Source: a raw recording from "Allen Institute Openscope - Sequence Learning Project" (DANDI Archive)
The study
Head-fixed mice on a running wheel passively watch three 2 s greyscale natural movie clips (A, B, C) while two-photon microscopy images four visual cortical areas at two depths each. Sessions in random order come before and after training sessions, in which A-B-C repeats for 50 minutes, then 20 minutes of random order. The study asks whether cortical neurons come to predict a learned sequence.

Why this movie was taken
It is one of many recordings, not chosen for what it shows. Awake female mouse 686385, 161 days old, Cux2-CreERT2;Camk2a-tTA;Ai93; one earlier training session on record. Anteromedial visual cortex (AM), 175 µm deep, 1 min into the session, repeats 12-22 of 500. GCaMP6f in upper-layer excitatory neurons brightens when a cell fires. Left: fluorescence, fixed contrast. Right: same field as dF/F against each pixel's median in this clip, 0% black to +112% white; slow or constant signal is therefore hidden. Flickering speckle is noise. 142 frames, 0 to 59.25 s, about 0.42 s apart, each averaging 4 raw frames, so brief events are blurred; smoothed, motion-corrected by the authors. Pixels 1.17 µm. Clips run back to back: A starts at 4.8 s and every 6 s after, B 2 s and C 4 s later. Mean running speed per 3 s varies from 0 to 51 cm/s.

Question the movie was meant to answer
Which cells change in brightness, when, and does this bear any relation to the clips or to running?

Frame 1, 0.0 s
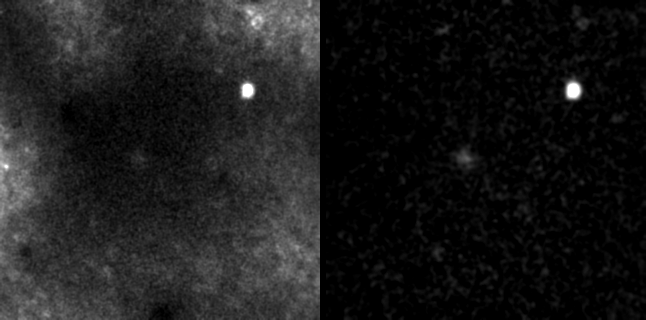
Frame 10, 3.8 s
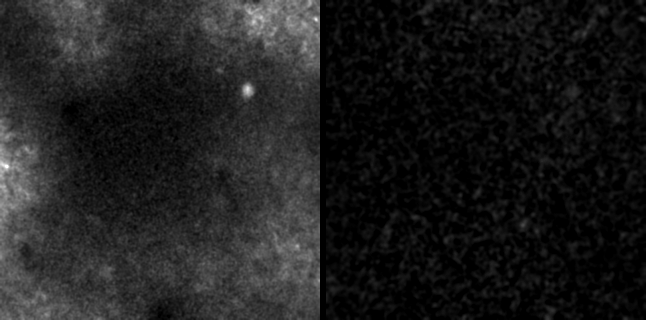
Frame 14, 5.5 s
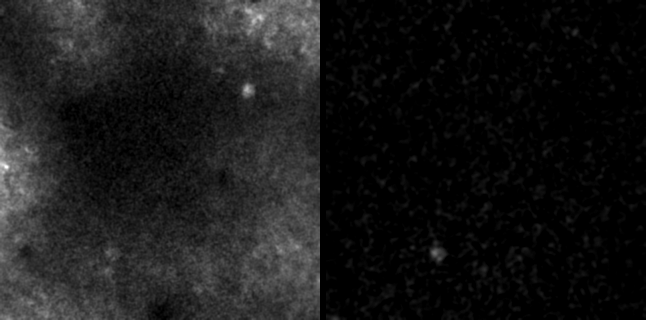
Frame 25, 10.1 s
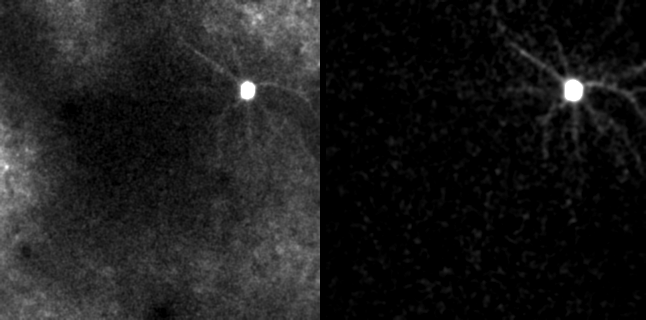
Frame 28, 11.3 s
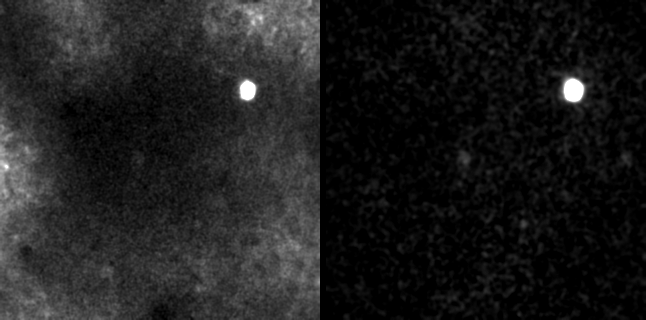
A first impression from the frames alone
One neuron bursts strongly enough to fill its dendrites only at low running speed, at three different clip phases. Frames: soma and branches saturate or light at 10.1 s (mid-C), 55.5 s (early B) and 59.2 s (early A). No burst appears between about 18 and 54 s while the mouse runs. Background and notes: mean speed was about 2, 14 and 0 cm/s around the bursts, against 20 to 51 cm/s for most of the silence; the summary gives a correlation of -0.72 with speed, and -0.61 in another session. Established: running lowers activity on average in AM. Inference: running or its arousal gates this cell almost all-or-none, which is stronger than a modest gain change. In an earlier session at rest it burst only now and then, so rest looks permissive rather than sufficient. Its high resting fluorescence leaves open unusual indicator expression or excitability.

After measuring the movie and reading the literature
A bright neuron that bursts only when running slows
In three one-minute recordings of one mouse, the same unusually bright visual-cortex neuron gave nine large bursts, all while the mouse was still or slow, and none in about 66 seconds of faster running, although this rests on only six bursts in the two recordings that contain running.

What could not be tested comes first. Whether this cell is silent in all running, and whether arousal rather than locomotion or time is responsible, needs the full sessions and pupil size. Neither is available. Counting only burst onsets, neither running clip is significant alone (p=0.10, 0.37).

What is seen: in three one-minute recordings over nine days, one AM neuron gave nine large bursts that lit its branches. All nine began in bins averaging 14 cm/s or less. None began in about 66 s at 20 cm/s or more. Six of the nine come from the two clips that contain running. One began in a bin averaging 14 cm/s, so 'at rest or on slowing' fits better than 'only at rest'. Shifting the traces against running gives a joint p of 0.036 for onsets and 0.0008 for time spent bright, the latter helped by slow decay.

The silence is not a lost focal plane: soma and surround keep their quiet brightness. Nor is the field silent. In the main movie the other 26 cells fire about equally in slow and fast time. In the second clip the other 38 fall from 0.75 to 0.49 events per second, so part of the effect may be shared. None of ten other cells with at least three events was rest-only. Matching other cells to a slow decay brings 4 of 26 to r=-0.4 in the main movie, but none to the target's values. Burst timing against the clips is scattered, with little power.

The cell is unusual: twice as bright as its surround at rest, no dark nucleus, slow somatic decay, and a multipolar arbor. High indicator level probably exaggerates the drama, and display clipping prevents any judgement of an all-or-none gate. Four-frame averaging cannot create the pattern but hides weak firing; excerpting one minute of seventy could produce an apparent absence.

The nearest paper opened, PMC8967903, reports many AM cells negatively correlated with running. V1 cells keep such preferences for two weeks (PMC5289925), and some V1 excitatory cells fire in inactivity (PMC9279161). Sst-Chodl interneurons behave similarly (PMC13645642), but the driver line makes an excitatory cell likelier. The dataset record does not mention the phenomenon. What is left as new is one vivid example in one mouse.

I conclude, at about 60%, that this is an extreme case of known running-suppressed cells, made conspicuous by strong labelling.

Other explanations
1. Chance clustering of a sparsely bursting cell: about 18%. For: six bursts, few state changes, onset p=0.10 and 0.37 singly. Against: joint onset p=0.036; silence in both running stretches.
2. Over-expressing or unhealthy, hyperexcitable cell as the main cause: about 12%, and a likely contributor to burst size. For: filled nucleus, twice surround brightness, slow soma decay. Against: stable for 9 days, fast dendritic decay, no field-wide event (far neuropil varies 1-2%). The population events of PMC5604087 occurred in 1 of 7 Cux2;Camk2a;Ai93 mice.
3. Off-target labelling of a low-arousal interneuron such as Sst-Chodl: about 7%. For: state preference, multipolar arbor. Against: the driver line is meant to restrict expression to excitatory cells (established); a burst came during brief slowing rather than long stillness.
4. Clip-driven response: about 2%. Phases scatter (n=6), and clips run on through the silence.
5. Focus or motion artefact: about 1%. Soma brightness is unchanged in running.

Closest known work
PMC8967903 (passages opened), nearest: Allen two-photon data including AM. Same: many cells negatively correlated with running, net negative in AM during stimuli; the Fig. 1b caption lists a monotonically decreasing example (V1 layer 2/3; figure not seen). Differs: population statistics, no cell followed over sessions, no arbor-filling bursts in the passages read.
PMC5289925 (passages opened): V1 cells keep a stable degree of locomotion modulation over 14 days, significant correlations -0.30 to 0.81. Same: stability. Differs: V1, other stimulus and indicator.
PMC9279161 (passages opened): in V1 some excitatory cells fire when there is no running and the pupil is small. Differs: area, burst form.
PMC13645642 (passages opened): Sst-Chodl interneurons active in quiet wake, suppressed in movement. Similar behaviour, different driver and presumed class.
PMC5604087 (passages opened): aberrant population events in Ai93 lines. Differs: population-wide.
Left as new: only this single example, its burst form and its recurrence in one mouse.

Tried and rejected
Focus or motion loss: rejected, soma and local background unchanged. Field-wide silence in running: rejected for the main movie; in rec_16015158 the strict event rate of others falls from 0.75 to 0.49/s, so a mild shared decrease remains possible. Epileptiform or population event: far neuropil varies 1-2% and correlates 0.42 and 0.12 with the cell. Clip locking: not found, low power. Graded speed relation within 20-51 cm/s: trace flat apart from rises up to 14%. Onset-only test: not significant in either clip alone. The uniqueness of the target's correlation is weaker once decay is matched. In the main movie 9 of 26 other cells had weakly negative correlations at shift p<0.05 without neuropil subtraction. The detector dropped the saturated target, so it was measured separately.
Processing: averaging four frames and fixed contrast cannot create bursts or state dependence, but they hide brief weak firing and clip the peaks, so burst sizes and 'all-or-none' cannot be judged. Each clip is one minute of a 70-minute session, so excerpting could produce an apparent absence. The median dF/F panel was used only to display branches.

